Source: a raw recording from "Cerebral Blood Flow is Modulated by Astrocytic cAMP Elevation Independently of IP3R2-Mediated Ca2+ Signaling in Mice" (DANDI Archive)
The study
The authors ask whether raising cAMP in astrocytes, which wrap the brain's blood vessels, changes vessel diameter, and whether this needs calcium release through the IP3 receptor type 2. A bacterial adenylyl cyclase that makes cAMP under blue light (bPAC) is expressed in mouse cortical astrocytes by AAV. Other recordings cover control mice, IP3R2 knockouts, startle and whisker stimulation.

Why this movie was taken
It is one of many recordings, not chosen for what it shows. A male C57BL/6j bPAC mouse, 10 weeks, under ketamine-xylazine, is given a 25 ms blue-light pulse. One-photon macroscope view of somatosensory cortex from above. Left: fluorescence of a red calcium indicator in astrocytes (brighter when calcium rises); vessels are dark, single cells are not resolved. Right: smoothed change from the first 14 s (mid-grey none, white brighter, black dimmer; -36.9% to +36.9%). Blood volume, movement and bleaching also change brightness; motion and bleaching are not corrected. 150 frames, 0 to 89.4 s, about 0.6 s apart, each averaging 3 raw frames from an excerpt of a longer recording. The pulse is expected at about 14 s, but its time is not stored in the file. Scale not recorded; the view may be rotated or mirrored.

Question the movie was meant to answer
Does the astrocyte calcium signal, or the appearance of the vessels, change after the blue-light pulse in a bPAC mouse, and if so when and where?

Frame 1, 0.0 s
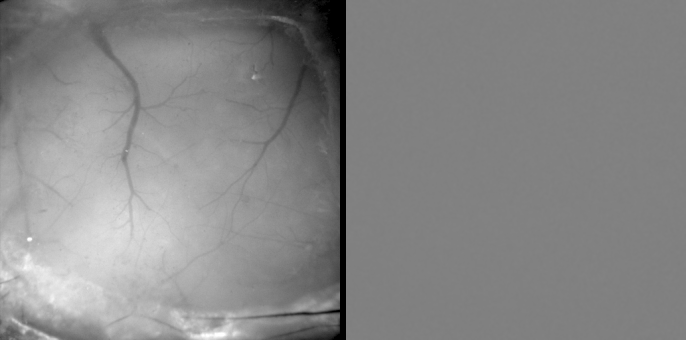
Astrocytes tile this patch of somatosensory cortex and press their endfeet against its vessels, so they sit between neurons and blood supply. In astrocytes generally, calcium rises largely when receptors coupled to Gq produce IP3, which opens IP3R2 on the endoplasmic reticulum. cAMP is a separate messenger, acting through PKA and Epac. Here bPAC lets a blue pulse raise cAMP inside astrocytes without a neurotransmitter, probing whether that alone changes their calcium or makes smooth muscle on nearby vessels relax or contract.

The cortex is now at rest, before the expected pulse. The indicator gives a diffuse glow pooled from many astrocytes and their fine processes, and its uneven brightness across the window probably reflects expression, illumination and overlying tissue as much as resting calcium. Two large surface vessels taper into fine branches, dark because blood absorbs light and contains no indicator; whether they are arteries or veins cannot be settled from this view. The change map is uniformly flat, in the close-up too, so no region of astrocytes departs clearly from its baseline average. Such quiet fits ketamine-xylazine, which suppresses spontaneous astrocyte calcium signals in other work, although local events in single cells would be blurred out here.

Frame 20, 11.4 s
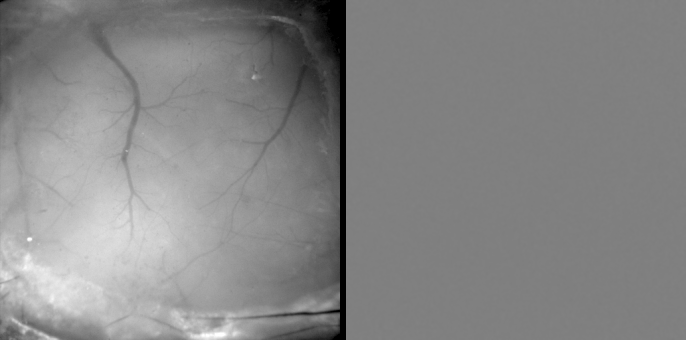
The astrocyte population stays at rest through 11.4 s. The calcium signal holds at its baseline average everywhere, with no wave or patch in the change map, and both large vessels and their branches keep the same apparent width and darkness.

This steadiness makes the cortex a usable reference. Spontaneous calcium surges across many astrocytes, swings in blood volume, movement and bleaching are all too small to show over these 11 s, so a large departure after the expected pulse would be hard to put down to ongoing drift. It also suggests that the light exciting the red indicator is not progressively driving bPAC, at least not enough to move calcium. The map cannot exclude a constant effect: bPAC has some dark activity in other work, and a steadily raised cAMP level would be absorbed into the baseline.

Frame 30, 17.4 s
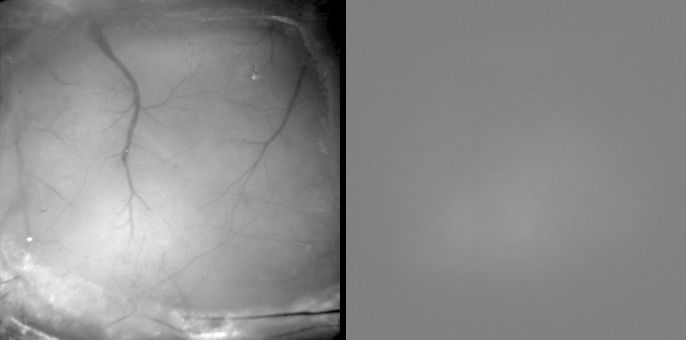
Astrocytes in the lower-central cortex have probably begun to raise their calcium. They hold at baseline through 15.6 s, show at most a trace of change at 16.2 s, and by 17.4 s brighten by a few percent in a broad, soft-edged patch. It reaches from the end branches of one large vessel toward those of the other, with a weaker extension up between them. Its diffuse shape suggests many astrocytes contributing rather than only endfeet.

If the pulse came near 14 s, the lag is 2 to 3 s. That argues against stray pulse light, which would appear at once, and leaves time for bPAC to make cAMP. How cAMP would then raise calcium is a guess: Epac could activate a phospholipase C that makes IP3, or PKA could sensitise IP3R2.

The vessels keep their apparent width, so reduced blood absorption is a less likely cause, though small capillary changes would be missed. A spontaneous or arousal-linked surge remains possible.

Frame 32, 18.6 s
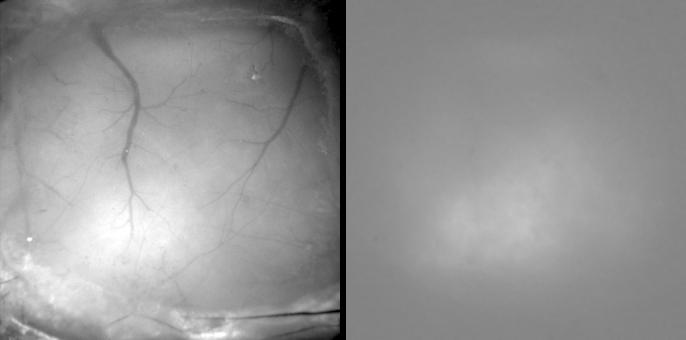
Astrocytes across the lower-central cortex are now clearly raising their calcium, which settles the tentative onset in the last note. In 1.2 s the indicator climbs from a few percent to roughly 15% above baseline at the centre of the patch. Each step is at least as large as the one before, so the rise has not begun to level off. In astrocytes generally, calcium promotes further opening of IP3 receptors, which could produce such a steepening, but so could more cells joining.

The patch strengthens mainly in place, brightest near the end branches of one large vessel and in the tissue beside them, while weaker signal widens around it and up between the vessels. With no clear travelling front, a drive shared by many astrocytes fits better than a wave from one source. Stronger expression or pulse light there could explain the centre.

The large vessels show no evident change in width, so calcium is rising before any visible vascular response.

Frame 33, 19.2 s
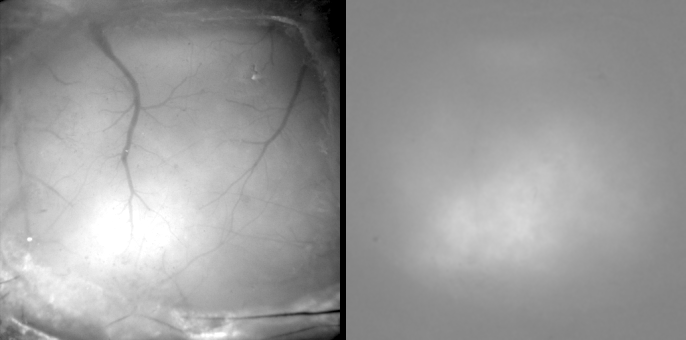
Astrocyte calcium is still climbing steeply. In this single 0.6 s step the indicator goes from roughly 15% to a little over 20% above baseline at the centre of the patch, so release into the cytosol still outpaces the pumps that clear it.

The two strongest areas, near the end branches of one large vessel and in the tissue beside them, brighten together without shifting, which again favours astrocytes responding in parallel over a wave handed from cell to cell. The arm reaching up between the vessels also strengthens, and a faint separate patch shows nearer the top of the window, so distant astrocytes are probably joining more weakly. Some of the broad halo may be light scattered from the active centre.

The large vessels keep their apparent width. A fall in blood absorption big enough to explain this rise would probably come with visible vessel changes, so calcium remains the better reading.

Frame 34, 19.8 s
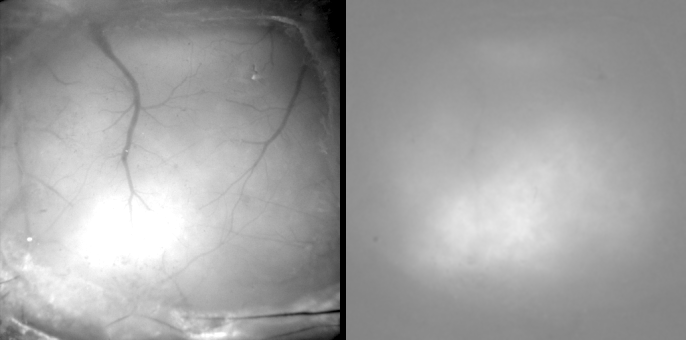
Astrocytes are still loading their cytosol with calcium, with no sign of levelling off. At the centre of the patch the indicator goes from a little over 20% to roughly 30% above baseline in one 0.6 s step, about as fast as before. Release is therefore still outrunning the pumps that return calcium to the stores and out of the cell.

The same two areas stay strongest while the tissue between them and the arm up between the vessels fill in, so more astrocytes, or more of each one's processes, are probably taking part. No front moves outward, which still favours parallel activation.

The large vessels keep their apparent width, but faint darker lines now follow some branches in the change map. The simplest reading is that blood, lacking indicator, brightens less than the astrocytes around it; slight dilation is possible but not shown. Glare hides the end branches of one vessel, so their width cannot be judged there.

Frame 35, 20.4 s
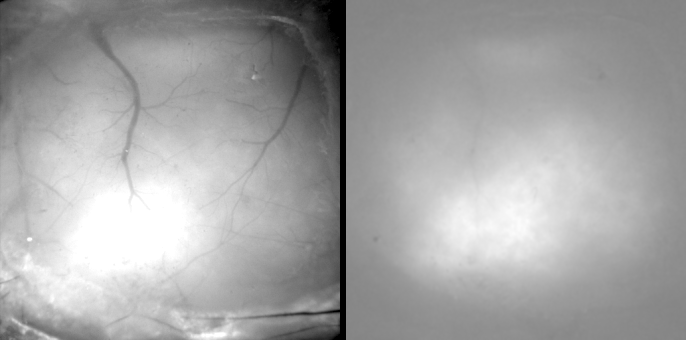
Astrocyte calcium is still rising, but the centre of the patch may be starting to slow. The indicator there goes from roughly 30% to about 35% above baseline, a slightly smaller step than the last. This could mean that pumps are beginning to catch up with release, that the stores have less left to give, or that the indicator is nearing its limit. One step cannot separate these, and the brightest spots are now close to the top of the map's scale.

The flanks keep gaining: the two strongest areas are merging, and the arm between the vessels and the tissue toward the second vessel brighten too. Weaker astrocyte responses are therefore still building in place, with no travelling front.

The line along the first large vessel is easier to follow in the change map, as expected if blood lags the brightening tissue around it. The vessel's visible trunk shows no clear change in width, so dilation or constriction remains undemonstrated.

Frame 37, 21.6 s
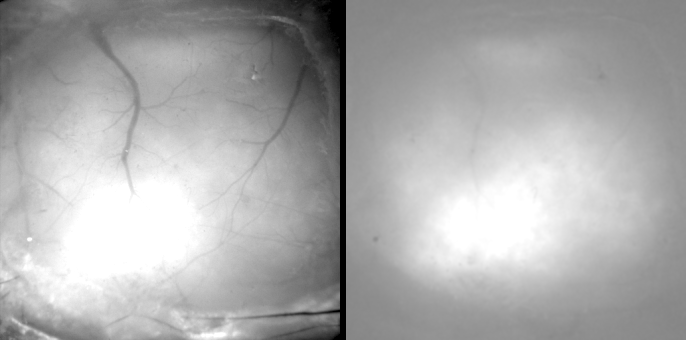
Astrocyte calcium is still rising across the lower-central cortex, now about 7 to 8 s after the expected pulse, but the rise is slowing. The two strongest areas have fused into one plateau, and the tissue around them, the arm between the vessels and the flank toward the second vessel gain about 4% in 1.2 s. Release is therefore still ahead of clearance in most responding astrocytes, long after a 25 ms pulse. A lingering drive would explain this: in oocytes, bPAC goes on making cAMP after a flash with a time constant of about 10 s (PMC8522238).

The centre now exceeds the map's +36.9% limit, so its flat look is not a calcium plateau. The slowing suggested at 20.4 s shows in tissue still within range: each 0.6 s step on the flank and the arm has fallen from over 3% at 19.8 s to about 2%. Because these areas are far below the centre's level, a saturating indicator is a less likely cause than release weakening or clearance catching up.

The large vessels' visible trunks keep their width. The first vessel's end branches have vanished into glare from the surrounding astrocytes, which is not evidence of constriction. Its line in the change map stays thin and faint, still explained by blood lagging brighter tissue.

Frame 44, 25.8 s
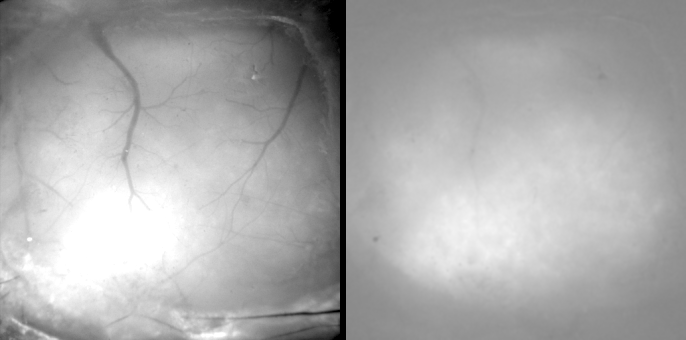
The astrocytes have passed their calcium peak, and clearance now exceeds release throughout the responding cortex. Tissue that stayed within the map's range peaked at about 23.4 s, roughly 9 s after the expected pulse, at about 24% above baseline on the flank and the arm and 30% near the lower edge. The centre was still clipped then, so its true height is unknown. By 25.8 s it is back in range, at about 30%.

The centre falls fastest while the flank toward the second vessel and the lower edge fade less, so the response evens out and its strongest part begins to shift from the original centre toward the window's lower margin. Astrocytes that responded most strongly may empty their stores or inactivate their IP3 receptors sooner, while pumps return calcium to the stores. Decaying cAMP could contribute, but cAMP is not measured. The shift comes from unequal fading, with no new rise at its edge, so it is not a wave.

As the glare recedes, the start of the first vessel's forked end branches reappears, confirming that they had been masked rather than closed. Both large trunks keep their width within about 1%, so this calcium surge has not yet produced a visible vascular response.

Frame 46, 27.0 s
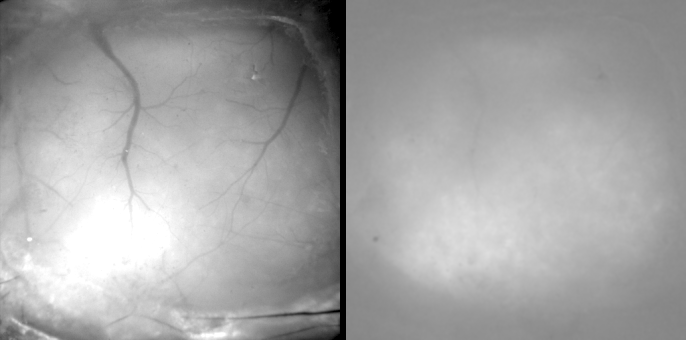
Astrocytes are still clearing calcium across the whole responding area. Over 1.2 s the indicator falls from about 30% to roughly 24-25% above baseline at the centre, and the flank toward the second vessel and the arm between the vessels lose nearly 4%. The centre's decline, about 3% per 0.6 s, is roughly half as fast as the steepest part of its rise. Release therefore outran clearance for a time, but clearance is of the same order, perhaps working against some continuing release. Slow unbinding of calcium from the indicator could add to the lag.

Because the centre fades fastest, the strongest remaining signal keeps drifting toward the window's lower margin, with no sharp retreating front. As the glare shrinks, more of the first vessel's end branches can be followed.

That vessel's line in the change map weakens as the astrocytes beside it dim, which supports the reading that it reflects blood lagging brighter tissue; a lasting dilation would tend to leave it dark. The large trunks keep their apparent width. More blood in unresolved capillaries could contribute to the dimming, but nothing here shows it.

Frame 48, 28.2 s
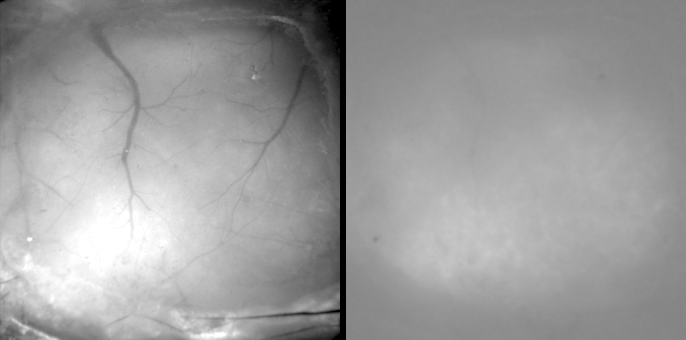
Astrocytes keep clearing calcium, and the decline has not yet begun to slow. At the centre the indicator falls from roughly 25% to about 19-20% above baseline in 1.2 s, much the same step as in the previous interval. Clearance that simply tracked the remaining excess should be slackening by now. The steady fall may mean that residual release is fading at the same time, though two steps on a pooled signal are weak evidence.

The flank toward the second vessel and the arm between the vessels dim together with the centre. A fine mottling persists within the fading patch, probably reflecting uneven expression or responses among groups of astrocytes, since single cells are unresolved.

The first vessel's end branches now stand out more clearly, while its line in the change map is almost gone, further favouring contrast with bright tissue over lasting dilation. Both trunks keep their apparent width about 14 s after the expected pulse, so any vascular response remains below what this view shows.

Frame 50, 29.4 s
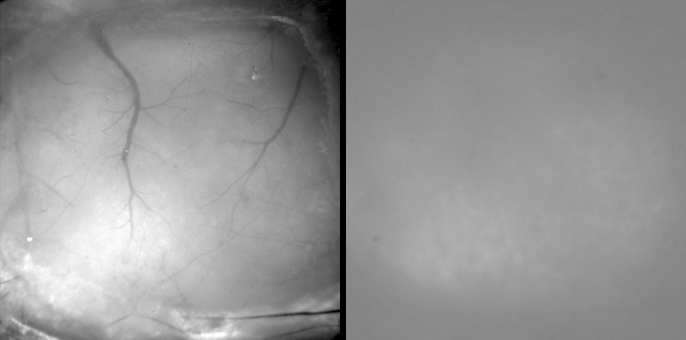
The astrocytes are still returning calcium toward rest at an undiminished pace. The indicator at the brightest remaining spots falls from roughly 19-20% to about 13% above baseline in 1.2 s, a third step of similar size, which makes the near-straight decline noted at 28.2 s more convincing. Fading residual release is one explanation. Others are pumps working close to saturation, which would clear calcium at a nearly constant rate, or growing blood absorption in unresolved capillaries. Whether the signal settles at baseline or falls below it would help narrow this.

The remaining response is a broad, shallow glow with weak mottling. The original centre, now about 11%, has fallen level with the tissue near the window's lower margin and is only some 3% above the flank toward the second vessel, so the astrocytes that rose highest have given up most of their lead. The first vessel's end branches are well exposed as the tissue glare falls, and its line in the change map is barely detectable. Both trunks keep their apparent width, with no visible dilation or constriction.

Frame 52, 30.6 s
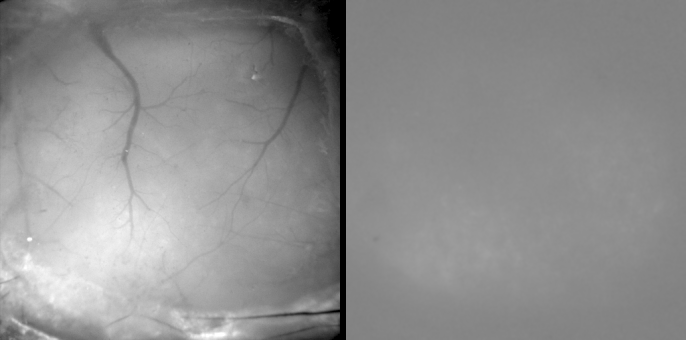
Astrocytes across the responding cortex have now cleared most of the calcium they released, about 16 to 17 s after the expected pulse. At the original centre the indicator falls from roughly 11% to about 6% above baseline in 1.2 s. This step is somewhat smaller than the earlier ones, so the straight decline noted at 29.4 s is starting to bend toward rest, as expected when pumps have less calcium left to remove.

The arm between the vessels still holds 3-4% and the flank toward the second vessel 4-5%. The largest excess, about 7-8%, now lies just beyond the first vessel's end branches and toward the window's lower margin, having passed from the original centre. The astrocytes that keep calcium raised longest are thus not quite those that responded first and most strongly, perhaps because those had more depleted stores or more strongly inactivated receptors.

No region has dropped below baseline, so there is no undershoot pointing to blood volume or bleaching yet. Both trunks keep their apparent width, and the first vessel's line in the map is almost gone.

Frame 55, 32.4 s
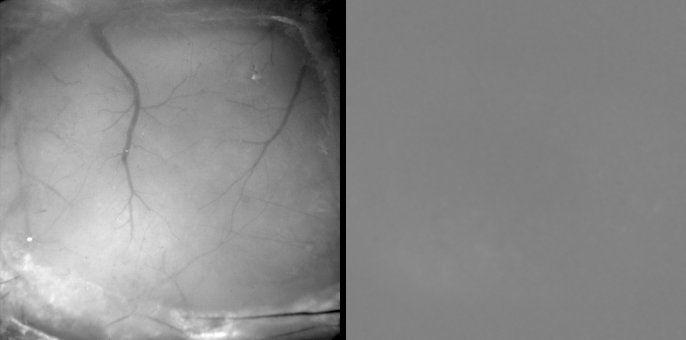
The astrocytes have brought calcium almost back to its resting average, roughly 18 s after the expected pulse. At the original centre the indicator falls from about 6% to under 1% above baseline in 1.8 s, a slower loss than the 5-6% per 1.2 s seen earlier. This supports the bend toward rest seen at 30.6 s: pumps have less excess calcium to remove, and little release seems to continue. If cAMP is still raised, it is no longer sustaining high calcium, perhaps because IP3 receptors have inactivated or the stores are depleted. Neither is measured.

Only a faint, mottled excess of 2-3% remains, toward the window's lower margin beyond the first vessel's end branches, while the tissue between the vessels matches its baseline average. Whether it stops there or sinks below is the next test, since any dip so far is under 1%, no larger than the slow drift before the pulse. Both trunks and the re-exposed end branches keep their apparent width, so the calcium surge has nearly ended without a visible change in these large vessels.

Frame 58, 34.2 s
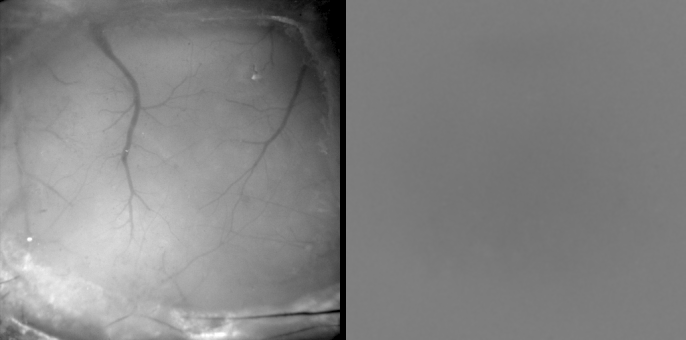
The astrocyte signal has now slipped below its resting average across most of the cortex that responded. It drops by 3-4% from 32.4 to 34.2 s, deepening in each frame, so this is more than flicker. The undershoot is broad and soft-edged. It is already about 3% at the original centre and between the two large vessels, and shallower toward the lower margin, where the last excess disappeared about a second later.

Bleaching is a poor explanation for so abrupt a step: the signal drifted down by less than 1% before the surge, then fell several percent within about 2 s as the continuation of the calcium decline. More blood in unresolved capillaries would absorb light and could produce this diffuse dimming. Equally, astrocytes could be holding calcium below rest because pumps overshoot, or stores are still refilling and resting release is reduced. These frames cannot separate the two. Both trunks and their branches keep their apparent width and no vessel-shaped dark line appears in the map, so dilation of these large vessels remains undemonstrated.

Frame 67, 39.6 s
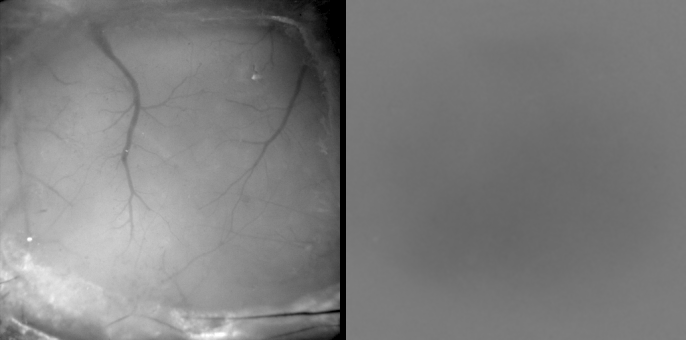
The astrocyte signal keeps sinking below rest, and the undershoot now covers much the same cortex that responded. At the original centre, near the first vessel's end branches, it deepens from about 3% to 7% below baseline, mostly by about 37.8 s and more slowly after that. The arm between the vessels and the flank have reached only about 5%, so the dip is now deepest where calcium rose highest. A weak dip near the top of the window matches the faint distant response seen at 19.2 s.

This overlap ties the undershoot to the earlier activation. Bleaching can account for little of it, since control mice given the same pulse have dimmed by only about 1-2% at this time. Responding astrocytes may be holding calcium below rest while depleted stores refill, or persistent cAMP may be favouring calcium removal. Alternatively, they may have triggered a delayed capillary blood-volume increase in the same tissue. The large trunks keep their apparent width and leave no dark outline in the map, so this vascular explanation remains unproven.

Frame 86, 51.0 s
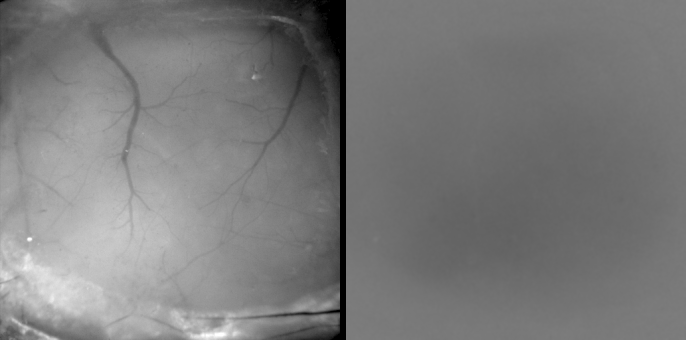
The responding astrocytes stay below their resting signal through 51.0 s, about 37 s after the expected pulse. The undershoot has levelled off: the original centre holds at about 8% below baseline, with about 6% on the flank and the arm. A plateau lasting over 10 s is too long for a brief pump overshoot. It fits slow store refilling or persistent cAMP signalling, but also a sustained rise in capillary blood volume. bPAC's own activity should have largely decayed, given a time constant near 10 s in oocytes (PMC8522238). Bleaching probably supplies about 2% of the loss, the amount seen in control mice by this time.

A faint line slightly brighter than its surroundings now follows both large vessels, strongest around 47.4 to 49.2 s and weaker by 51.0 s. Blood without indicator would dim less than the astrocytes beside it, the reverse of the earlier dark line. Control mice, which show no calcium surge, also develop such lines as their tissue slowly dims, so the line is weak evidence for constriction. The trunks keep their width within about 1%, so nothing here supports dilation of the large vessels.

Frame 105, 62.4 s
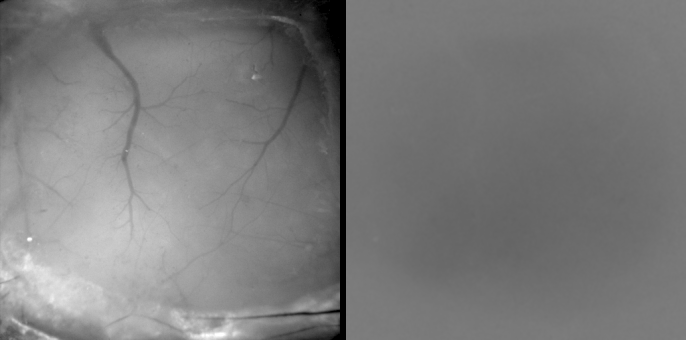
The responding astrocytes stay below their resting signal, with no second calcium rise about 48 s after the expected pulse. The original centre has eased slightly, from about 8% below baseline at 51.0 s to a little over 7%, mainly before 57 s. Control mice keep dimming slowly over the same period, so bleaching is probably hiding more recovery than this, although its rate in this mouse is not measured separately. Whatever holds the signal down still lasts tens of seconds: store refilling, lingering cAMP signalling or extra capillary blood all remain possible.

The thin brighter line along both large vessels strengthens at 60.6 s and weakens by 62.4 s, without disappearing. Its lasting part fits blood dimming less than the tissue beside it, as in control mice. Its flicker is shared by both vessels and comes without a sideways shift of the tissue, so small changes in blood content, calibre or focus are possible. Neither trunk shows a lasting change in width.

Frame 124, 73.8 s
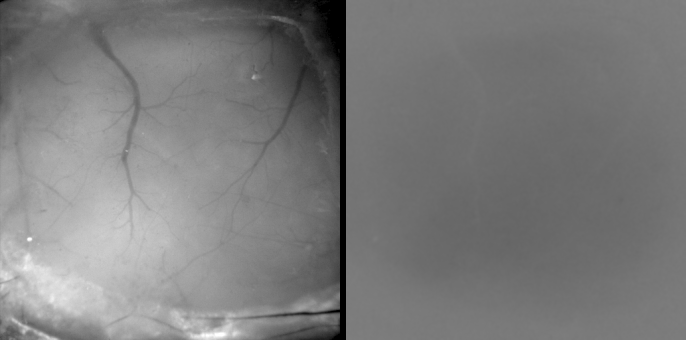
The responding astrocytes remain below their resting signal about 60 s after the expected pulse, with no second calcium rise. The loss is now about 7% at the original centre and 6% on the flank toward the second vessel, where it was 8% and 6% at 51.0 s, so the undershoot is evening out. The centre has eased while the flank and the window's edges have not. A slowly recovering centre with bleaching spread over the whole field would produce this. The persistence does not separate prolonged low calcium from extra capillary blood.

The thin brighter line along the first vessel persists, and at 73.8 s can be followed from the trunk into an end branch, with a similar line along the second vessel. Blood there is absorbing slightly less relative to the tissue around it. The same lines grow in control mice without any calcium surge, so slower dimming of the light over blood is a simpler reading than narrowing. The tissue has not shifted sideways, though focus changes remain possible. The trunks hold their width within about 1%, so sustained constriction is not shown, and dilation gains no support.

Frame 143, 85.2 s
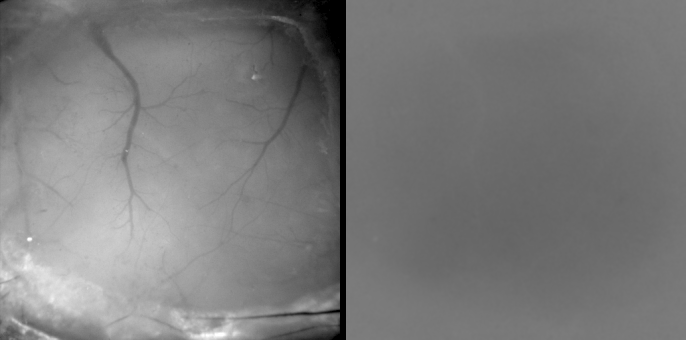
The responding astrocytes stay below their resting signal to about 71 s after the expected pulse, with no second calcium rise. The raw loss is little changed, about 7% at the original centre and 6% on the flank toward the second vessel, so the evening out noted at 73.8 s continues. A steady raw level need not mean that astrocytes are steady: control mice have lost 3-4% to slow dimming by this time. If this mouse bleaches similarly, the astrocytes' own deficit has probably shrunk to around half of what it was at 51.0 s.

A transient pump overshoot is now very unlikely. Slow store refilling, a lasting cAMP effect and extra capillary blood all remain possible, and neither cAMP nor blood volume is measured independently.

The thin brighter line along the first vessel strengthens at 81.6 to 82.2 s and weakens by 85.2 s without vanishing, and a similar line follows the second vessel. This fits a lasting contrast between blood and slowly dimming tissue, with small added fluctuations, rather than progressive narrowing. Both large trunks keep their apparent width, so the single calcium surge and long undershoot still have no demonstrated large-vessel counterpart.

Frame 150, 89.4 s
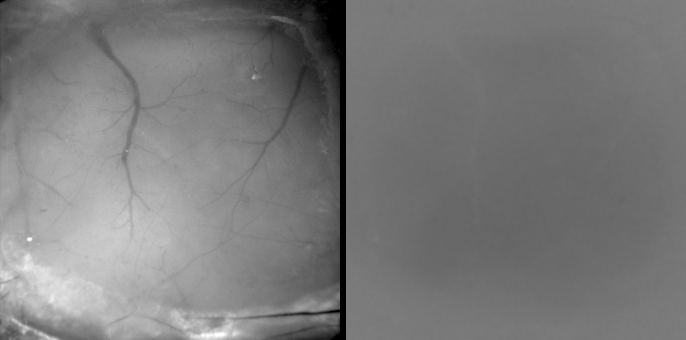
The responding astrocytes end the recording still below their resting signal, about 75 s after the expected pulse, with no second calcium rise. The loss stays near 7% at the original centre and 6% on the flank. About half could be the slow dimming that control mice also show, so astrocytes have probably recovered part of the way. Store refilling, lasting cAMP signalling and extra capillary blood remain unseparated for the rest.

The thin brighter lines along both large vessels persist to 89.4 s. Because control mice develop them too, they are better explained by tissue dimming more than blood than by narrowing caused by astrocyte cAMP. Neither trunk measurably changes width, and no dark line suggests dilation.

Overall, the astrocytes produced one calcium surge, starting 2 to 3 s after the expected pulse, peaking near 23 s and ending by about 33 s, before the long undershoot. Three other bPAC recordings of the study, including one from this animal, surge at the same time, whereas two control mice given the pulse show none. This points strongly to bPAC as the cause, even without a stored pulse time. IP3R2-knockout mice would test the calcium source.

